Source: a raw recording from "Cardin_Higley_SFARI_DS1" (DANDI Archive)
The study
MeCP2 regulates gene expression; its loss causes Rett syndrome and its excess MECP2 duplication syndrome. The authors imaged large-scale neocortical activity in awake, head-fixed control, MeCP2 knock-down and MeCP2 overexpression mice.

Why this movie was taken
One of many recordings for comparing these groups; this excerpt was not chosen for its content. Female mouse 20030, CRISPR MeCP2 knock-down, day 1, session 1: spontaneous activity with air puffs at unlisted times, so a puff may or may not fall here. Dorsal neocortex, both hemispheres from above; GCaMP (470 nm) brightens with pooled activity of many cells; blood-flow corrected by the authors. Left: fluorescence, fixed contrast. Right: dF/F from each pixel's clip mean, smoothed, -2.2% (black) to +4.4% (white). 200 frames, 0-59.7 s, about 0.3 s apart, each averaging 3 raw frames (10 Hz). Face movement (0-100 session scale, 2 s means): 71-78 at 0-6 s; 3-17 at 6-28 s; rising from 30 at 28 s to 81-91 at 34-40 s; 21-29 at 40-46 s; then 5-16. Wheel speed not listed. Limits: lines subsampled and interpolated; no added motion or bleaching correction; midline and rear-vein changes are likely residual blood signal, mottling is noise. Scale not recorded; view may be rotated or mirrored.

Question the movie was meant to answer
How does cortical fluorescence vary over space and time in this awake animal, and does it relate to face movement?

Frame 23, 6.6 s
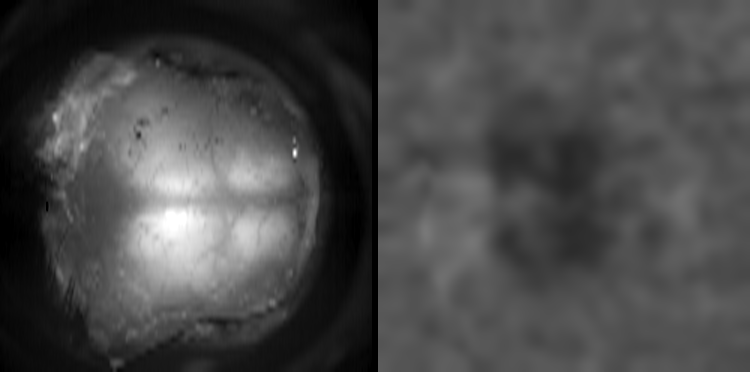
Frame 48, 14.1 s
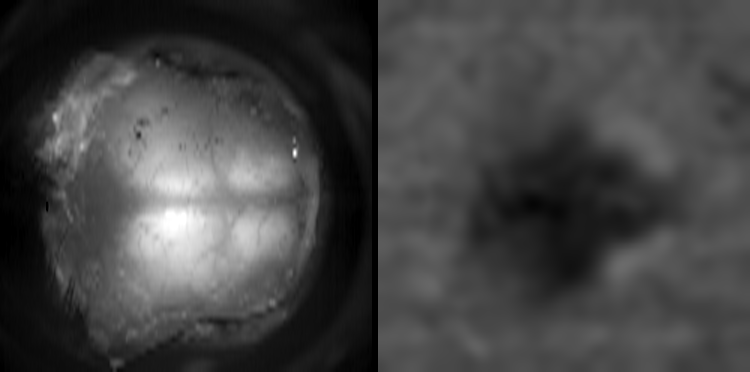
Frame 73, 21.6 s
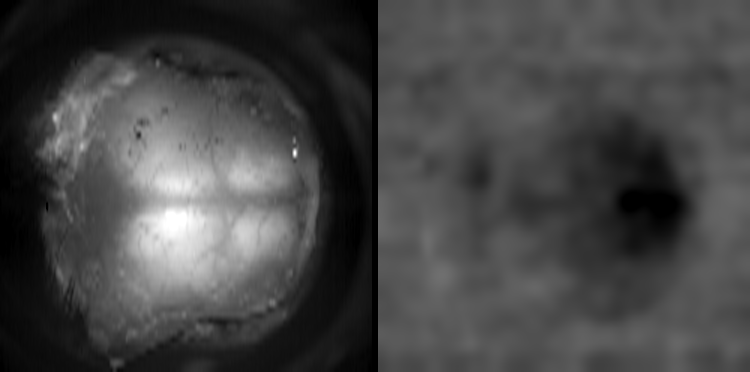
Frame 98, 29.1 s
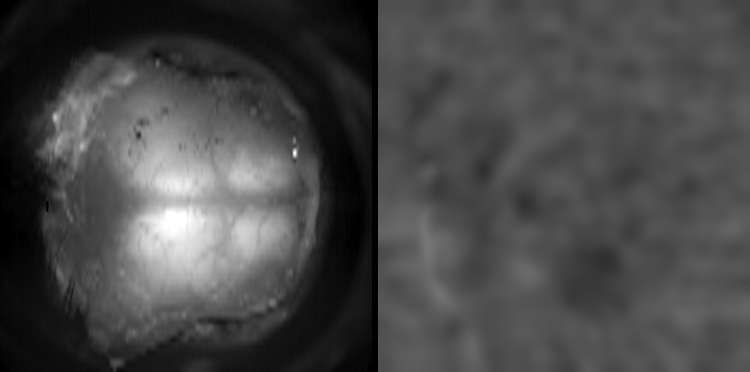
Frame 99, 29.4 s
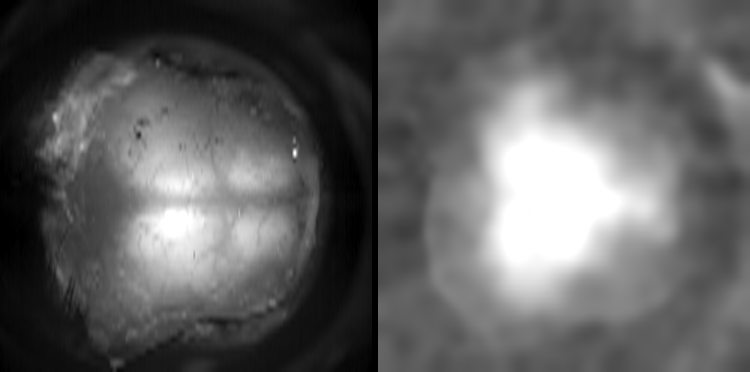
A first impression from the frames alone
Both post-movement quiet periods run through a similar order of regional states, ending in a deep frontal-midline trough about 16 s after movement falls. Seen in frames and notes: after the first fall in face movement the cortex shows a posterior-medial trough (6.6-11.1 s), frontal pulses (11.4-12.3 s), a posterior trough with frontal bands (14.1-15.6 s), a near-average state (18 s), a one-sided mid-lateral focus (18.9-19.5 s), then a frontal-midline trough deepest at 21.9 s. After the second fall it shows a posterior-medial trough (41.1-42.6 s), frontal bands (44.1 s), a posterior trough with frontal bands (45.9-47.7 s), a shallow state (51 s), the one-sided focus (52.2-52.5 s), then a frontal-midline trough deepest at 56.1 s. The notes treat these as independent fluctuations. Inference: quiet wakefulness may unfold in an ordered way from movement offset, for example as neuromodulatory tone declines and the low state moves from posterior-medial to frontal cortex. A slow blood-volume or metabolic sequence, or chance with only two repeats, could also give this.

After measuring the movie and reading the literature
Back-to-front cortical dimming after movement stops: tentative
After this mouse stopped moving, the back of its cortex dimmed first and the front became relatively dimmer 10-17 seconds later, in both lulls of one minute, but a fixed step-by-step sequence is not shown and blood signal could explain the slow change.

What the claim needs and lacks comes first: many movement offsets, a reference channel and pupil size. None is available here, and one test I could run went against a purely neural reading. When the frontal-midline signal is regressed out, the late frontal low survives at 1 of 5 offsets. That signal mixes sinus blood with medial frontal cortex, so the result does not prove blood, but it leaves blood open.

What is seen is simpler. When this mouse stops moving, the whole dorsal cortex dims within about a second. In 2 of 2 lulls the posterior-medial cortex drops more at once, and later the front becomes relatively dimmer. Frontal cortex off the midline is lowest 16-17 s after each drop. Five patterns taken from the first lull find best matches in the second in the same order.

The detailed sequence does not hold. Only slow content repeats; detail faster than about 3 s does not. Sliding one lull against the other gives as good a match about one time in ten. The first late trough is frontal, the second covers the whole cortex, and the darkest frames are partly one-frame global dips. The lateral focus and the posterior trough return out of order. Two minima this close in latency have about a 13% chance.

In other mice the timed frontal trough appears in 0 of 3 usable movies. A looser contrast, front lower relative to posterior at 13-17 s than in the first 6 s, has the same sign in 3 of 3, one with an inferred offset. For the two with recorded behaviour the joint p is 0.041, but 0.12 with windows moved one second, and absolute frontal signal shows nothing. Each hemisphere alone keeps the sign; one alone is not significant jointly.

My reading is a slow front-back difference in leaving the moving state, about 0.4, with residual blood (0.3) and chance alignment of slow fluctuations (0.25) close behind. A fixed neuromodulator-driven programme is unlikely (0.05) and its mechanism untested. Smoothing may spread sinus signal into cortex, and the excerpt holds only two offsets.

No source paper was found. The nearest opened paper reports raised anterior M2 for 3 s after spontaneous walking stops, which resembles the early half. Region-specific slow movement effects are also known. Only the late relative frontal low could be new, and it is not established.

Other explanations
1. Residual blood-volume or venous change after movement: about 0.3. For: regressing the frontal midline removes most of the contrast at 4 of 5 offsets; the rear-vein patch correlates 0.90 with the frontal midline over the clip and 0.51 in quiet frames; the sinus darkens through the control's lull. Against: leaving out midline rows keeps the repeat; the vein patch has its smoothed minimum at 9.3 s in lull 1, not 21.6 s. Needs the reference channel, which is not available.
2. Ongoing infraslow front-back alternation not tied to movement, two lulls aligning by chance: about 0.25. For: circular-shift p about 0.1; posterior trough returns at 59.4 s, front-minus-posterior turns positive at 27-28 s, before the next sustained movement. Against: sign agrees at the 3 new offsets.
3. Fixed ordered programme of regional states driven by falling neuromodulatory tone (first reader): about 0.05. For: template order kept. Against: no fast-detail repeat, unlike second trough, out-of-order recurrences, 0 of 3 in other movies. No pupil or neuromodulator data.
4. Splice, motion or saturation: low. The off-cortex background patch stays within about 0.5%; clipping touches peaks and a few dark frames. Not tested by registration.

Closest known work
Nearest: PMC10120783 (passages opened). Widefield calcium; in the 3 s after spontaneous locomotion stops, anterior M2 activation is raised. Same: front relatively high just after stopping. Differs: walking, 3 s window, no later frontal low in the passages read. Left as possibly new: only the relative frontal low at 13-17 s, which is unproven.
PMC5883328 (passages opened): voltage imaging, area-specific mono- or biphasic effects of running, early filter phase 0-10 s. Same: slow area-dependent courses. Differs: bout onset, no post-offset order.
PMC10238096 (passages opened): cholinergic and noradrenergic axons aligned to whisking offset and walking; bears on mechanism only.
PMC13345138 (passages opened): infraslow and hemodynamic states change dwell time with behaviour; no order from offset in the passages read.
PMC11931294 (abstract only): locomotion changes blood in large cerebral veins; supports the blood rival.

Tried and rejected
- Fixed fine-grained sequence: fails the high-pass test, p=0.51-0.60. The same statistic detects the slow repeat.
- Fixed-latency absolute frontal trough: p 0.44 and 0.26 in main, joint 0.35 elsewhere.
- Proportional scaling of front to posterior: regressing front on posterior leaves a contrast.
- Midline rows as the sole source of the repeat: correlation unchanged without them, but regressing their signal removes most of the cross-movie contrast, so blood stays open.
- Phase-randomised p-values not relied on; shift tests used.
- Tests needed and impossible here: many offsets at full rate, reference channel, pupil, full-rate face and wheel traces. One last literature search was refused.
- Processing: subtracting a clip mean cannot make a time course, but sets what looks like trough or normal. Averaging 3 raw frames hides detail below 0.3 s. Smoothing and line interpolation can mix sinus into nearby cortex. Damping dim pixels shrinks lateral signal. The excerpt holds only 2 offsets, and lull 2 is cut 19.7 s after face movement falls, so a later, deeper trough could be missed.

